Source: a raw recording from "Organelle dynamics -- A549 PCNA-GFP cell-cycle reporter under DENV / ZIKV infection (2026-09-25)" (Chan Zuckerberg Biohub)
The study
A549 human lung adenocarcinoma cells, endogenously tagged with PCNA-GFP (a cell-cycle reporter that marks DNA replication foci in S phase), were seeded at 70,000 cells per well. They were left uninfected or infected with dengue or Zika virus at MOI 5, and imaged live in 3D on the mantis correlative label-free and light-sheet microscope. The archive holds 33 fields for each condition.

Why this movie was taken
It is one uninfected control field (well C2), for comparison with the infected wells; it was not chosen for any event. Left panel: PCNA-GFP fluorescence (white), an archive projection that may not span the cells' whole depth, shown at gamma 0.55 with fixed contrast; the brightest parts can saturate. Right panel: label-free phase of the same field, one plane. 91 frames, 30 min apart, from 3 h to 48 h after the other wells were infected; 0.227 µm per pixel. No correction for bleaching, drift or focus was added. No channel reports infection, and the virtual-stain channels are not shown. Fields of one well can overlap, so they are not independent replicates.

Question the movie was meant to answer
How do PCNA-GFP signal, cell-cycle behaviour and cell appearance change, if at all, over about two days without virus?

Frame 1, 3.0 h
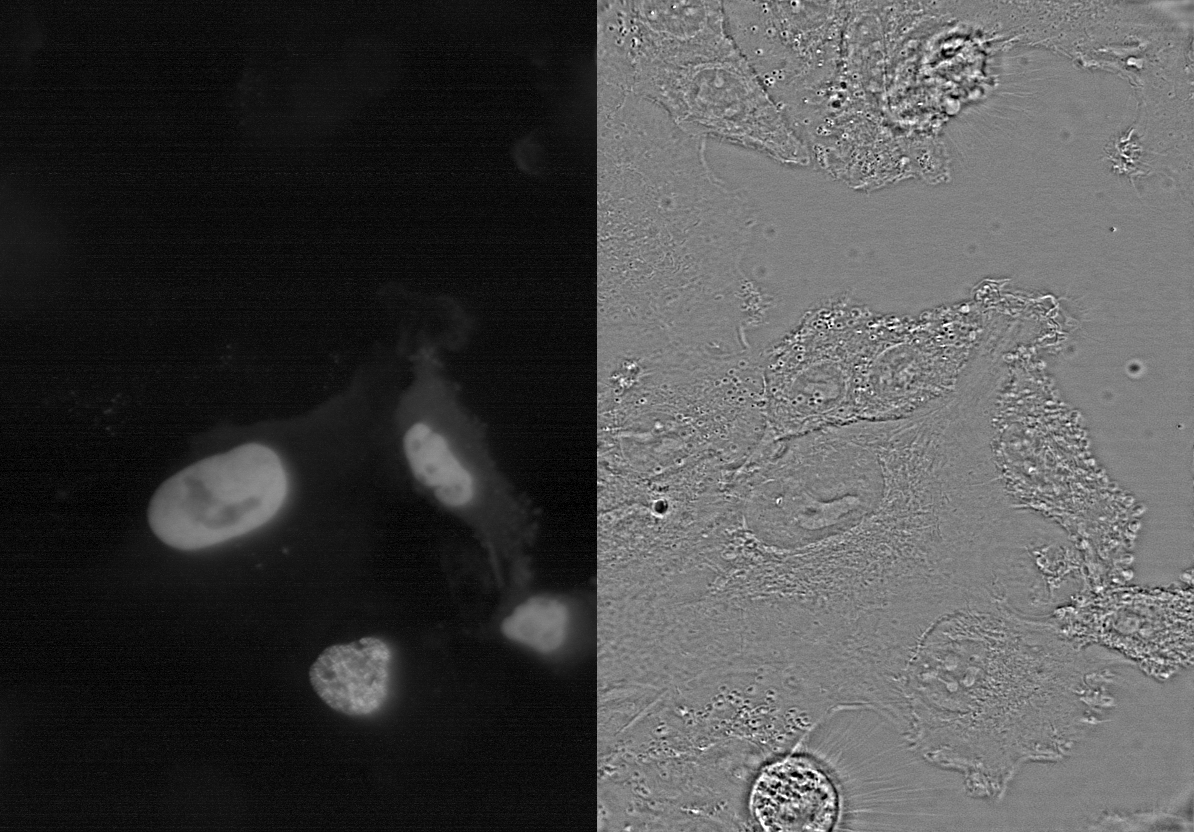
These A549 lung carcinoma cells carry GFP on PCNA, the ring-shaped clamp that holds DNA polymerases on the template. In other work, PCNA is diffuse in the nucleoplasm in G1 and G2, gathers into replication foci during S phase, and spreads through the cell when the nuclear envelope breaks down at mitosis. Without virus, this field provides the baseline for how cells cycle, move and die over two days.

The population is sparse and unsynchronised. The spread cell near the bottom is replicating its DNA, since PCNA is gathered into many fine grains across its nucleus. The large oval nucleus and the elongated one hold smooth PCNA excluded from the nucleoli, which fits G1 or G2; one frame cannot separate these. The large nucleus, roughly 34 µm long and about twice the area of the replicating one, may be in G2 or polyploid. The nucleus at the right edge is also mostly diffuse.

Many cells visible in phase, including the two granule-rich neighbours of the large cell, show almost no PCNA-GFP. They may be untagged, low expressers or quiescent, so the reporter follows only a subset. At the bottom, a rounded cell held by retraction fibres could be mitotic or dying; its lack of signal leaves this open.

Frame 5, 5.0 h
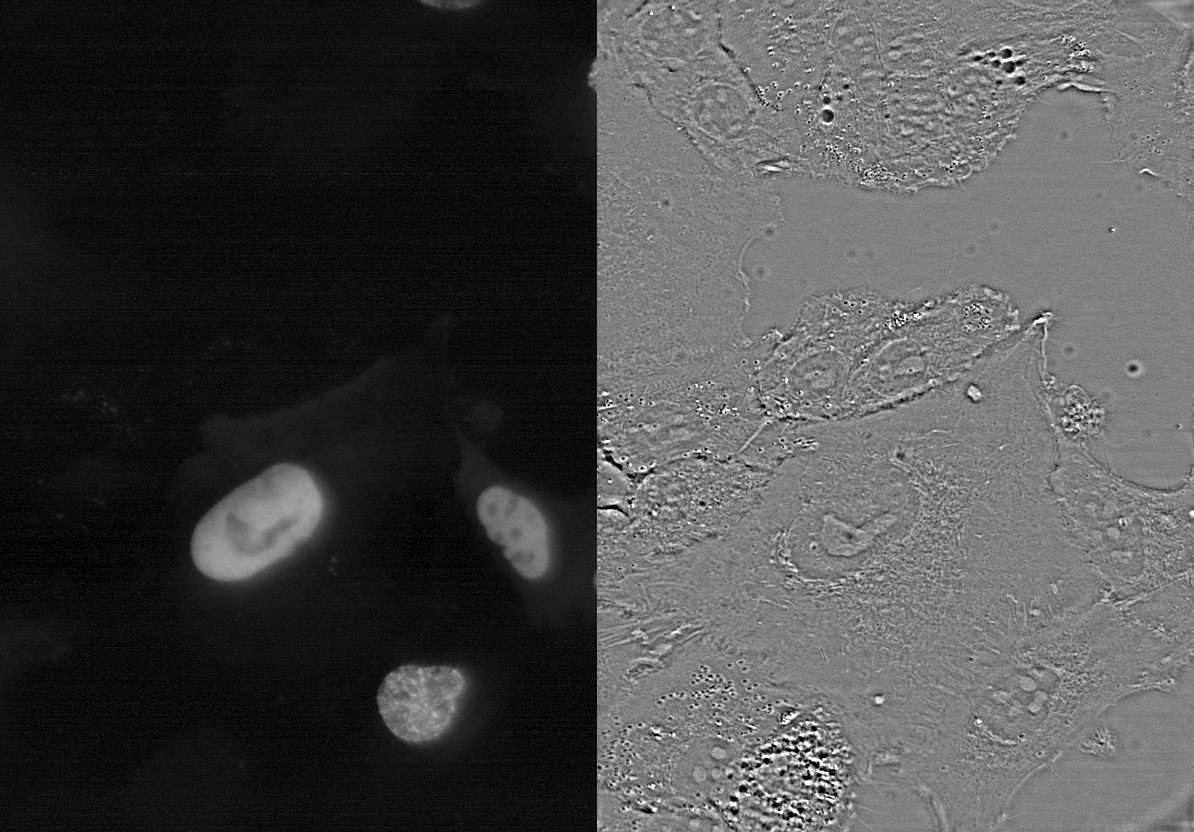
The cells are mainly respreading and crawling over these two hours, while their cell-cycle states hold. The elongated cell loses its ruffled, contracted outline by 3.5 h and flattens. Its nucleus is first squeezed into a lobed shape, then widens into an oval as the cell spreads, probably because a flatter, broader cell compresses it less from the sides. The refractile cell at the top also flattens by about 4 h. Such shared relaxation suggests recovery from handling or temperature change, though ordinary motility could contribute.

The replicating cell keeps granular PCNA throughout its nucleus as it migrates, and its nucleus briefly indents and recovers. Fine foci across the whole nucleus fit early to mid S phase. The large nucleus and the elongated cell's nucleus stay smooth, so neither visibly enters S phase.

The rounded bottom cell is replaced by a flattened, granule-rich one by 3.5 h, without a visible daughter pair, so it probably reattached rather than divided or died.

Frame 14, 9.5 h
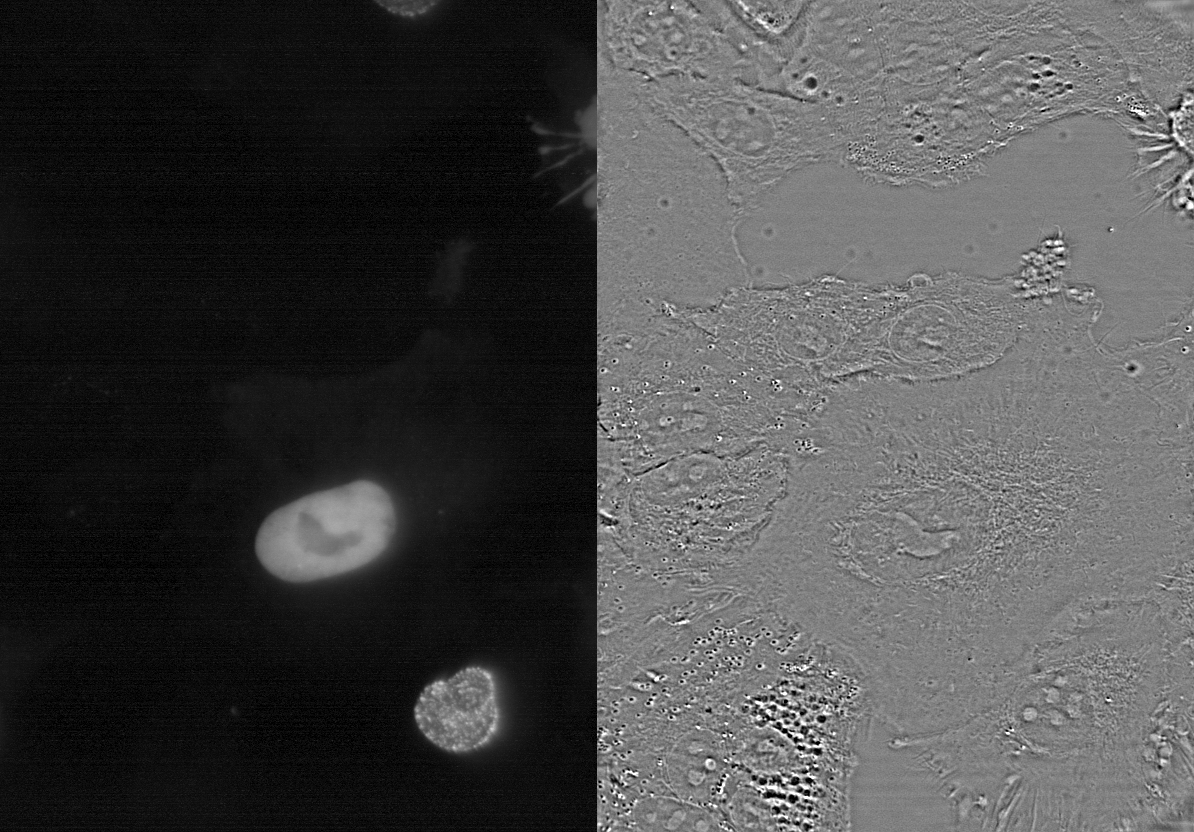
The replicating cell near the bottom is advancing through S phase. Fine PCNA grains persist across its nucleus until about 8 h, then by 9.0–9.5 h the foci become brighter and more distinct, many of them lining the nuclear rim and outlining rounded internal regions, probably nucleoli. In other mammalian cells, this shift marks mid S phase, when polymerases move from open euchromatin to heterochromatin at the lamina and nucleoli. This cell has been replicating for at least 6.5 h. The large nucleus turns as its cell moves but keeps smooth PCNA, so it shows no S-phase entry.

The elongated cell crawls out of the field by about 8 h, its nucleus lobed and smooth. A small granule-rich body near its trailing side becomes motile and fan-shaped, with weak GFP and no visible nucleus; it is probably a shed, actin-driven cytoplasmic fragment.

At 9.5 h a rounded cell at the upper right edge has PCNA-GFP in its retraction fibres. Mitotic release of PCNA could explain this, but simple retraction could too.

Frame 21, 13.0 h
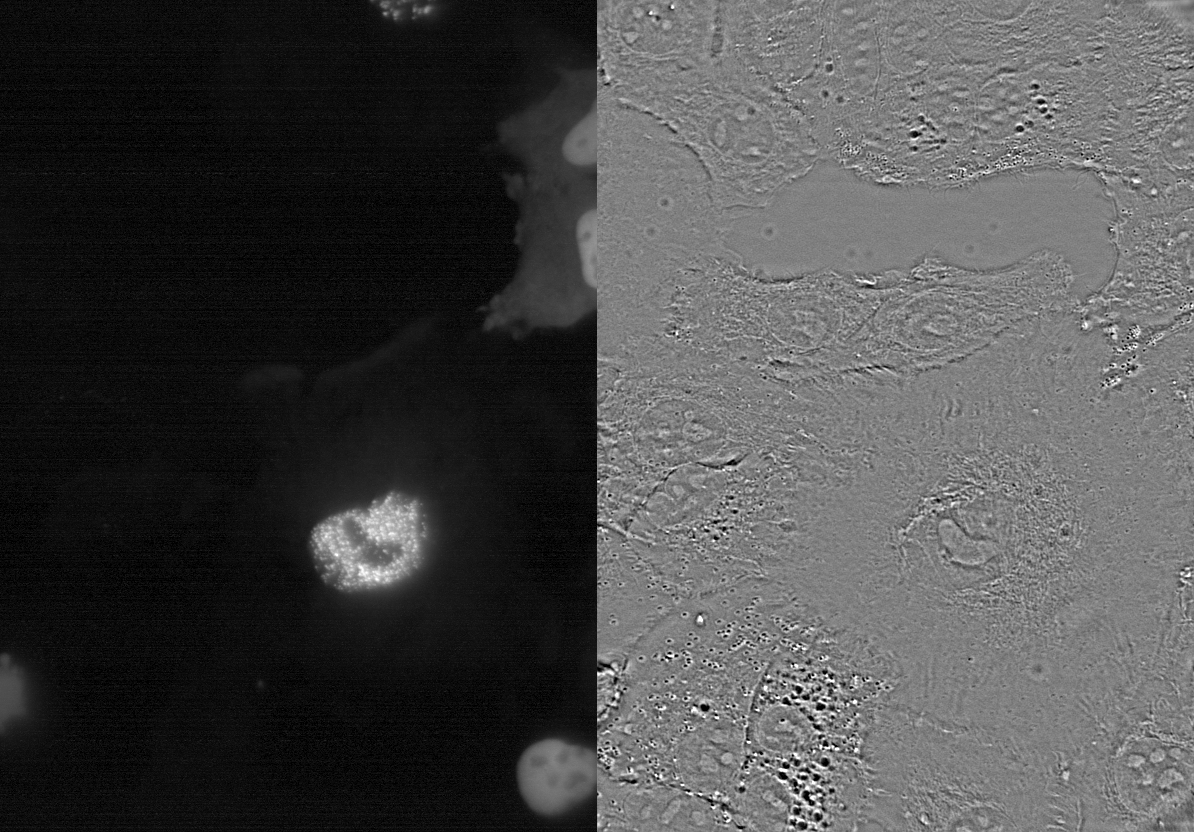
Two cells cross opposite boundaries of S phase. In the lower cell, PCNA gathers into fewer, coarser foci through 11–12 h, typical of late-replicating heterochromatin, then turns smooth with dark nucleoli by 12.5 h. Clamps have probably come off finished DNA, putting the cell in G2 after at least 9 h of visible replication. The nucleus at the top edge now has similarly coarse foci, so it is probably in late S.

The large nucleus, smooth until 12.0 h, becomes grainy at 12.5 h and densely punctate at 13.0 h. Clamp loading at S-phase entry is the likeliest cause, favouring G1, possibly polyploid, over G2. Yet it also shrinks and turns lobed, so mechanical stress or PCNA recruitment to damage remains possible.

The rounded cell at the upper right respreads by 10 h, and two smooth nuclei then appear in GFP-containing cytoplasm. This strengthens the mitotic reading, although no chromosome separation or cleavage was seen.

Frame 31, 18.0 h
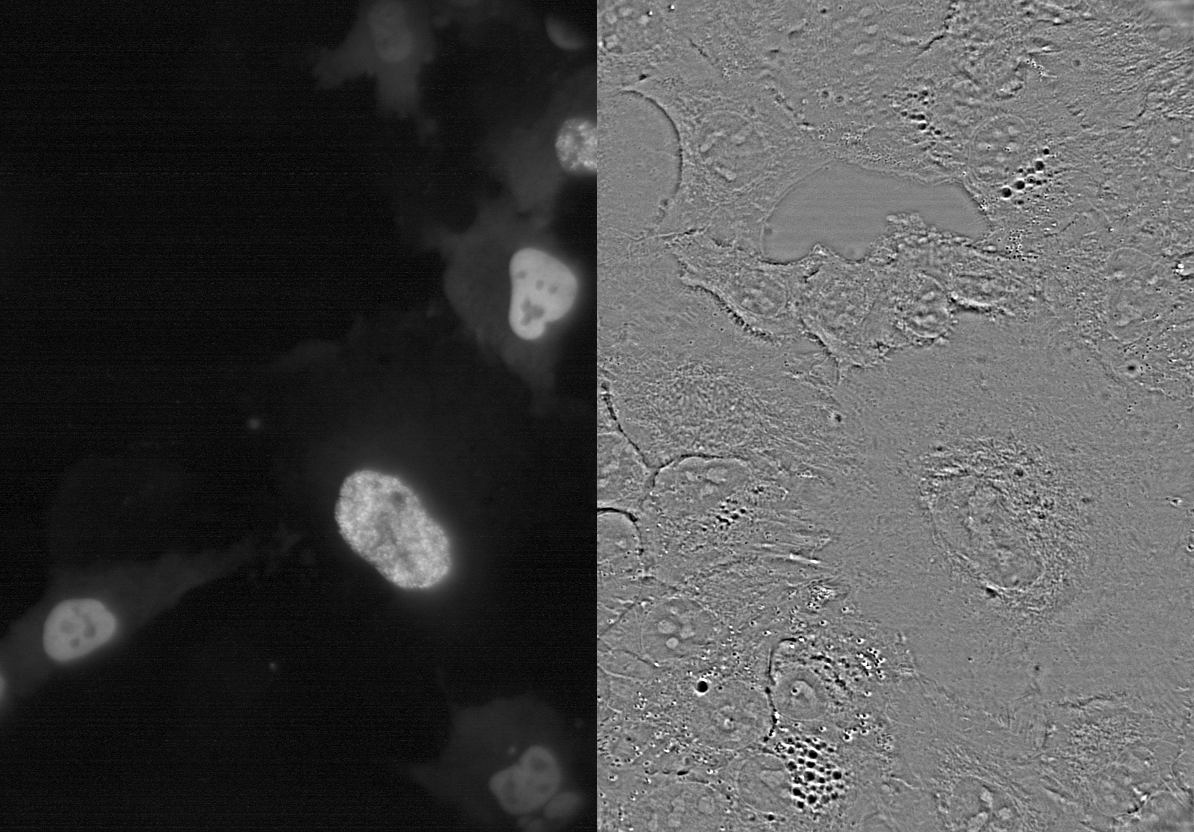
Cells now run through G2, mitosis and S-phase entry side by side. The lower cell probably divides: at 15.0 h it is rounded with PCNA spread throughout, as expected after nuclear envelope breakdown, and by 16.0 h it is flattening and two separate groups of dim, lobed nuclei are re-importing PCNA. That gives a G2 of about 2.5 h. A tiny PCNA-containing body beside one of these nuclei from 17.0 h may be a micronucleus. The top nucleus loses its coarse foci by 14 h, PCNA fills its rounded cell at 17.5 h, and by 18 h a dim nucleus lies in GFP-filled cytoplasm. It has probably divided too, after a G2 of about 3.5 h.

The large nucleus keeps fine foci for 5 h while regaining a smooth oval shape, which favours S phase over transient mechanical stress. One presumed daughter at the upper right turns grainy at 17.5 h, probably entering S, while its sister stays smooth.

Beside the cell-free gap, two neighbouring unlabelled cells divide in turn: the first is round at 16.0 h and two by 16.5 h, and the second rounds up, blebs at 17.0 h and is two by 17.5 h. Lack of PCNA-GFP therefore need not mean quiescence.

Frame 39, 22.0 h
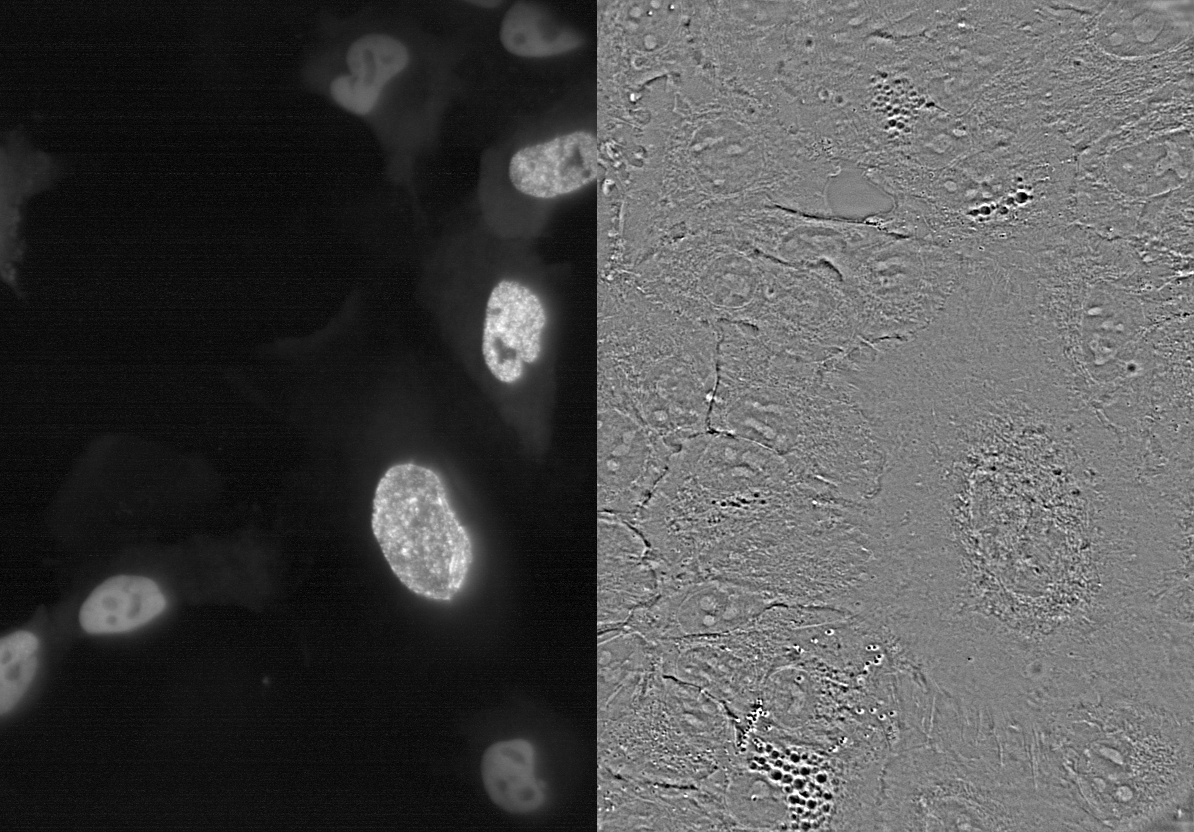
Both presumed sisters at the upper right are now in S phase. The one still smooth at 19.0 h is filled with PCNA foci at 19.5 h, about 2 h after its sister. That puts their G1 phases near 8 and 9.5 h; one explanation for such similar values is that sisters inherit similar levels of the regulators that set S entry. Its foci start out strikingly patchy, then become finer and more even by 22 h. Unlike the large nucleus, it does not clearly shrink as the foci appear, so contraction need not be part of entering S.

The large nucleus reaches mid S after about 9 h of replication: from 21.5 h, brighter foci line its rim and a fold along one side. This progression further supports ordinary replication over damage.

At the top, the presumed post-mitotic nucleus brightens relative to its cytoplasm, consistent with PCNA re-import in G1. Unlabelled cells spread across most of the cell-free gap. One cell on the left contracts onto retraction fibres at 18.5 h and is no longer contracted by 19.5 h; division is possible but not shown.

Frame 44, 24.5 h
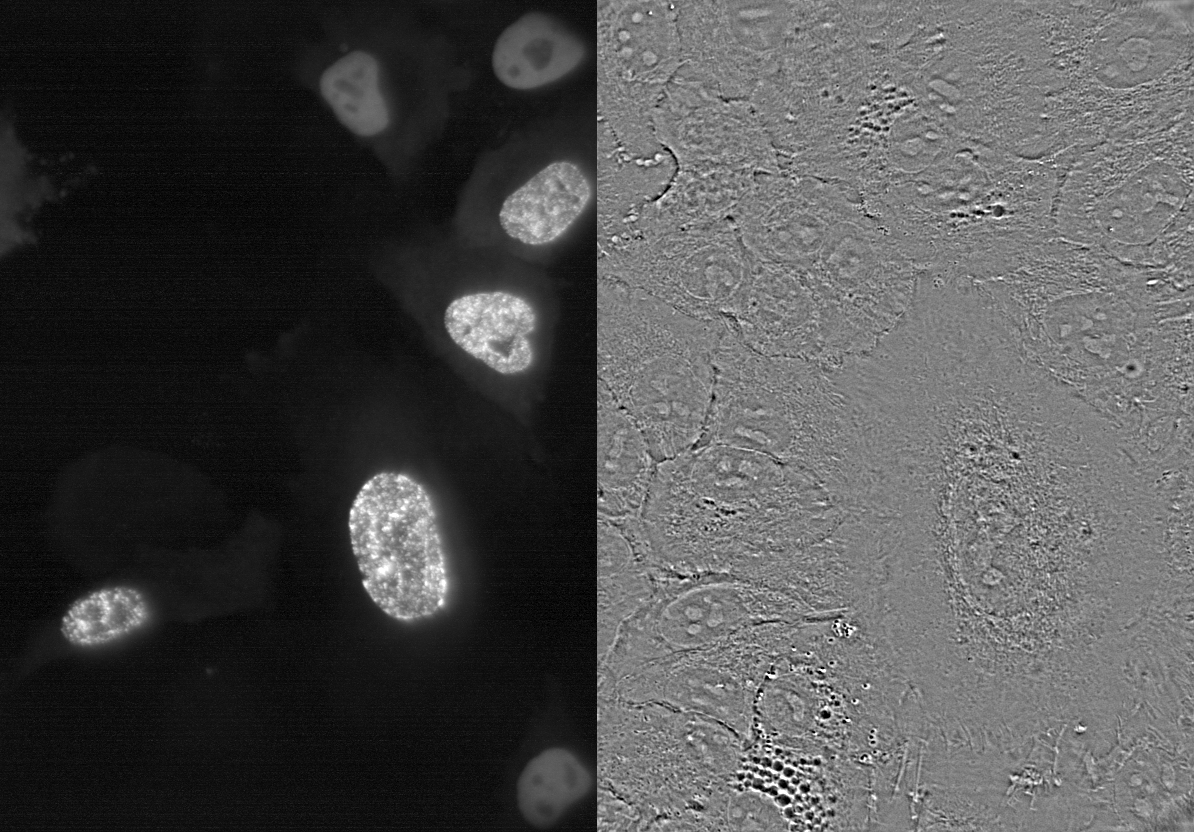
Two more cells enter S phase while the large nucleus moves into its later stages. At the left edge, one nucleus turns grainy by 22.5 h and has left the field by 24.0 h. Its neighbour stays smooth until 24.0 h and is densely punctate at 24.5 h, so clamp loading became visible within 30 min. They may be sisters, but their origin is unknown. This nucleus also starts with coarse, patchy foci, as one upper-right sister did; coming straight from smooth, that favours S entry over late S, though a damage response is not excluded.

The large nucleus trades fine grains for fewer, brighter foci by 24.0–24.5 h, both at its rim and inside. After about 12 h of replication, heterochromatin is probably being copied. The upper-right sisters keep fine foci, while the top and bottom nuclei stay smooth. So does a nucleus in the upper right corner, which has shown no foci since it came into view at 17.5 h, so not every labelled cell here is replicating within this window.

At the upper left, two rounded, unlabelled cells lie in contact at 24.0 h and are flat by 24.5 h, probably just-divided daughters, though no cleavage was captured.

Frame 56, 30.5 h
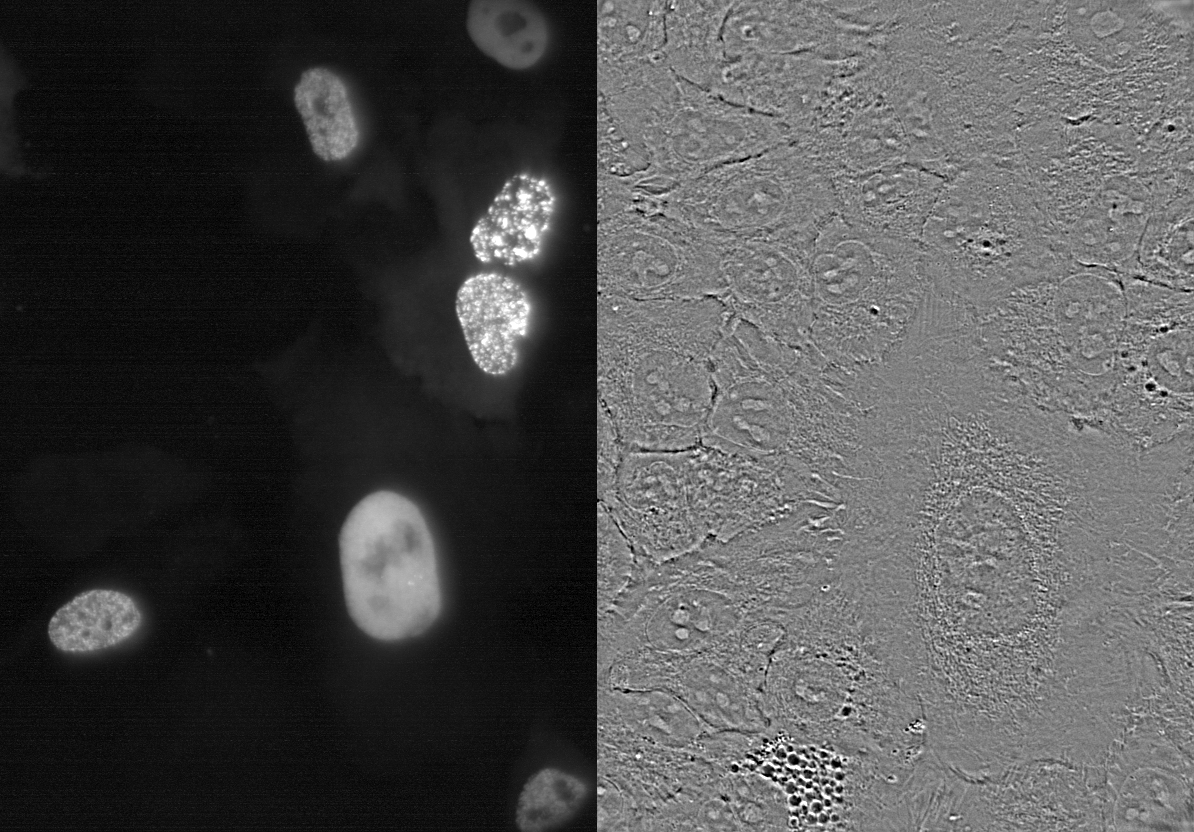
Six labelled nuclei move forward through S phase on staggered schedules. The large nucleus finishes replicating: its PCNA gathers into coarse, bright foci by 26.0 h, then is almost wholly diffuse at 26.5 h, with a few dots left mainly at the rim, perhaps the last heterochromatin to be copied. Its S phase lasted about 14 h, and smooth PCNA since then fits G2, already longer than the lower cell's.

The top nucleus gains foci at 26.0 h and the bottom one at 29.0 h. Both start patchy, and become finer by 30.5 h. The left nucleus does the same while enlarging, which supports early S over late S or damage. The bottom nucleus can be followed back to those that re-formed after the lower cell's mitosis, so its G1 lasted about 13 h, against about 8 h in the top nucleus. G1 length therefore varies widely before the layer closes.

The upper-right sisters diverge slightly: one has large, sparse late-S foci, while the other still has many smaller ones. On the left, a cell with very faint PCNA-GFP is round at 28.0 h and two dim cells by 28.5 h, a likely division by a low expresser. Unlabelled cells are round at 25.0 and 25.5 h and flat half an hour later; mitosis is likely but unproven.

